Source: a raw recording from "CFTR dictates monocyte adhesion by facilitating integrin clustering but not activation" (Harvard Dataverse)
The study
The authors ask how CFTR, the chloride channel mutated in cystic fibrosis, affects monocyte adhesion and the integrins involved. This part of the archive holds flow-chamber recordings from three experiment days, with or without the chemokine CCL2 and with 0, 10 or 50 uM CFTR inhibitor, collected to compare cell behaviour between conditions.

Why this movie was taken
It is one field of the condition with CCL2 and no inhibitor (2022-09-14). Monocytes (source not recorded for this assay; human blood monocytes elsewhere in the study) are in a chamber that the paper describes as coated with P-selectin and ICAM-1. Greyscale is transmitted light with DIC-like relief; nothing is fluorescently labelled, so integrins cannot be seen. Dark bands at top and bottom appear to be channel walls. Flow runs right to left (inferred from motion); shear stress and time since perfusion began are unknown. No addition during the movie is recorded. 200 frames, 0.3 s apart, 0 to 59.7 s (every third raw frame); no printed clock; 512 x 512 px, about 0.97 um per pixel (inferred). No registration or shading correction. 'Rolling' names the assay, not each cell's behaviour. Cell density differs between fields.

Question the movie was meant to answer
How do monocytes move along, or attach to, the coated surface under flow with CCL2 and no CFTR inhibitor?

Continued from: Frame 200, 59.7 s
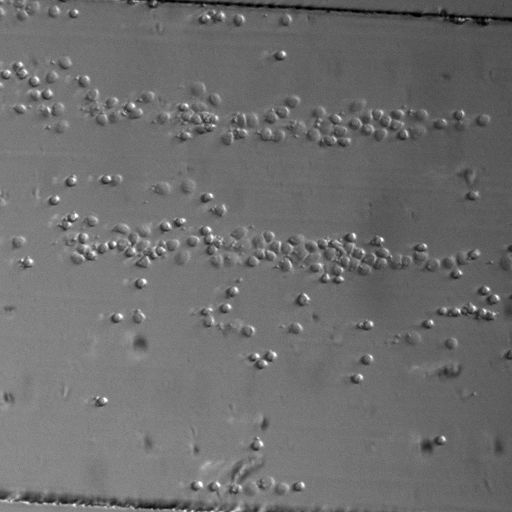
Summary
In other work, P-selectin tethers PSGL-1 through short-lived bonds, while CCL2 signalling through CCR2 activates β2 integrins to hold ICAM-1 (PMC13685610). Here, flattened monocytes already occupied the surface at 0 s and almost all held position until 59.7 s. Round monocytes rolled among them, mostly at 1-5 µm/s, with abrupt skips and braking that suggest bonds breaking and re-forming. Attached cells sometimes slowed rollers, sometimes blocked them and sometimes let them speed across.

A clump entered by about 4.8 s, braked and stretched into a file that held nearly fixed from about 20 s. A round cell joined it at about 19 s, rolled over it to the front and left again near 25.5 s. A second clump entered at about 45.6 s and crossed the lower band by stops and dashes without settling.

No roller visibly spread, but some monocytes stopped while still round. The cell that had led the file rolled until about 36 s, then moved less than 2 µm from 36.9 to 59.7 s. A lower-band roller that stopped against a neighbour by 3 s also stayed to the end.

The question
Partly answered. With CCL2 and uninhibited CFTR, monocytes showed stable adhesion, slow rolling, skipping, detachment, new capture and occasional conversion from rolling to sustained stopping. Comparing 0.0 with 59.7 s shows the held, flattened cells and the displaced rollers. The frames at 34.2, 37.5 and 59.7 s show the file in place and its former leader coming to rest.

Two other CCL2 fields from the same day also have flattened cells in bands. Two fields without CCL2 have almost none: nearly all cells are round and rolling. Over 6 s, about nine in ten tracked objects moved less than 2 µm with CCL2, against less than a third without. This fits CCL2 promoting arrest and spreading, although perfusion time and cell density were not matched.

The movie cannot show whether β2 integrins cause the stopping, because round cells could be held by many selectin bonds and the flattened cells attached before recording. It also cannot isolate CFTR's effect; that needs matched inhibitor fields.

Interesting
1. Monocytes can stop while round, quickly or slowly. The former leader went from about 4 to under 1 µm/s within about 3 s; another on the open coating slowed from about 0.7 µm/s (0-16.5 s) to 0.2, then 0.1, and did not measurably move from 48.6 s. Integrin activation or clustering could do this. Confidence: high for the stopping, low for the cause. Test: block LFA-1 and Mac-1 separately, or image activation-reporting antibodies.

2. Adherent monocytes form bands along the flow, which rollers and clumps repeatedly encounter. Bands lie at different places in the other CCL2 fields. They could grow by L-selectin-PSGL-1 secondary capture, or reflect uneven coating. Confidence: high for the encounters, low for the origin. Test: record from first perfusion, map the coating, and block L-selectin.

3. Some rollers carry granules; the former leader stopped with one directly downstream, and a small roller apparently picked one up while crossing a patch of them. Platelets or fragments might add bonds or aid clumping. Confidence: low; association is not cause. Test: label CD41, deplete platelets, and compare the stopping of granule-bearing and bare cells.

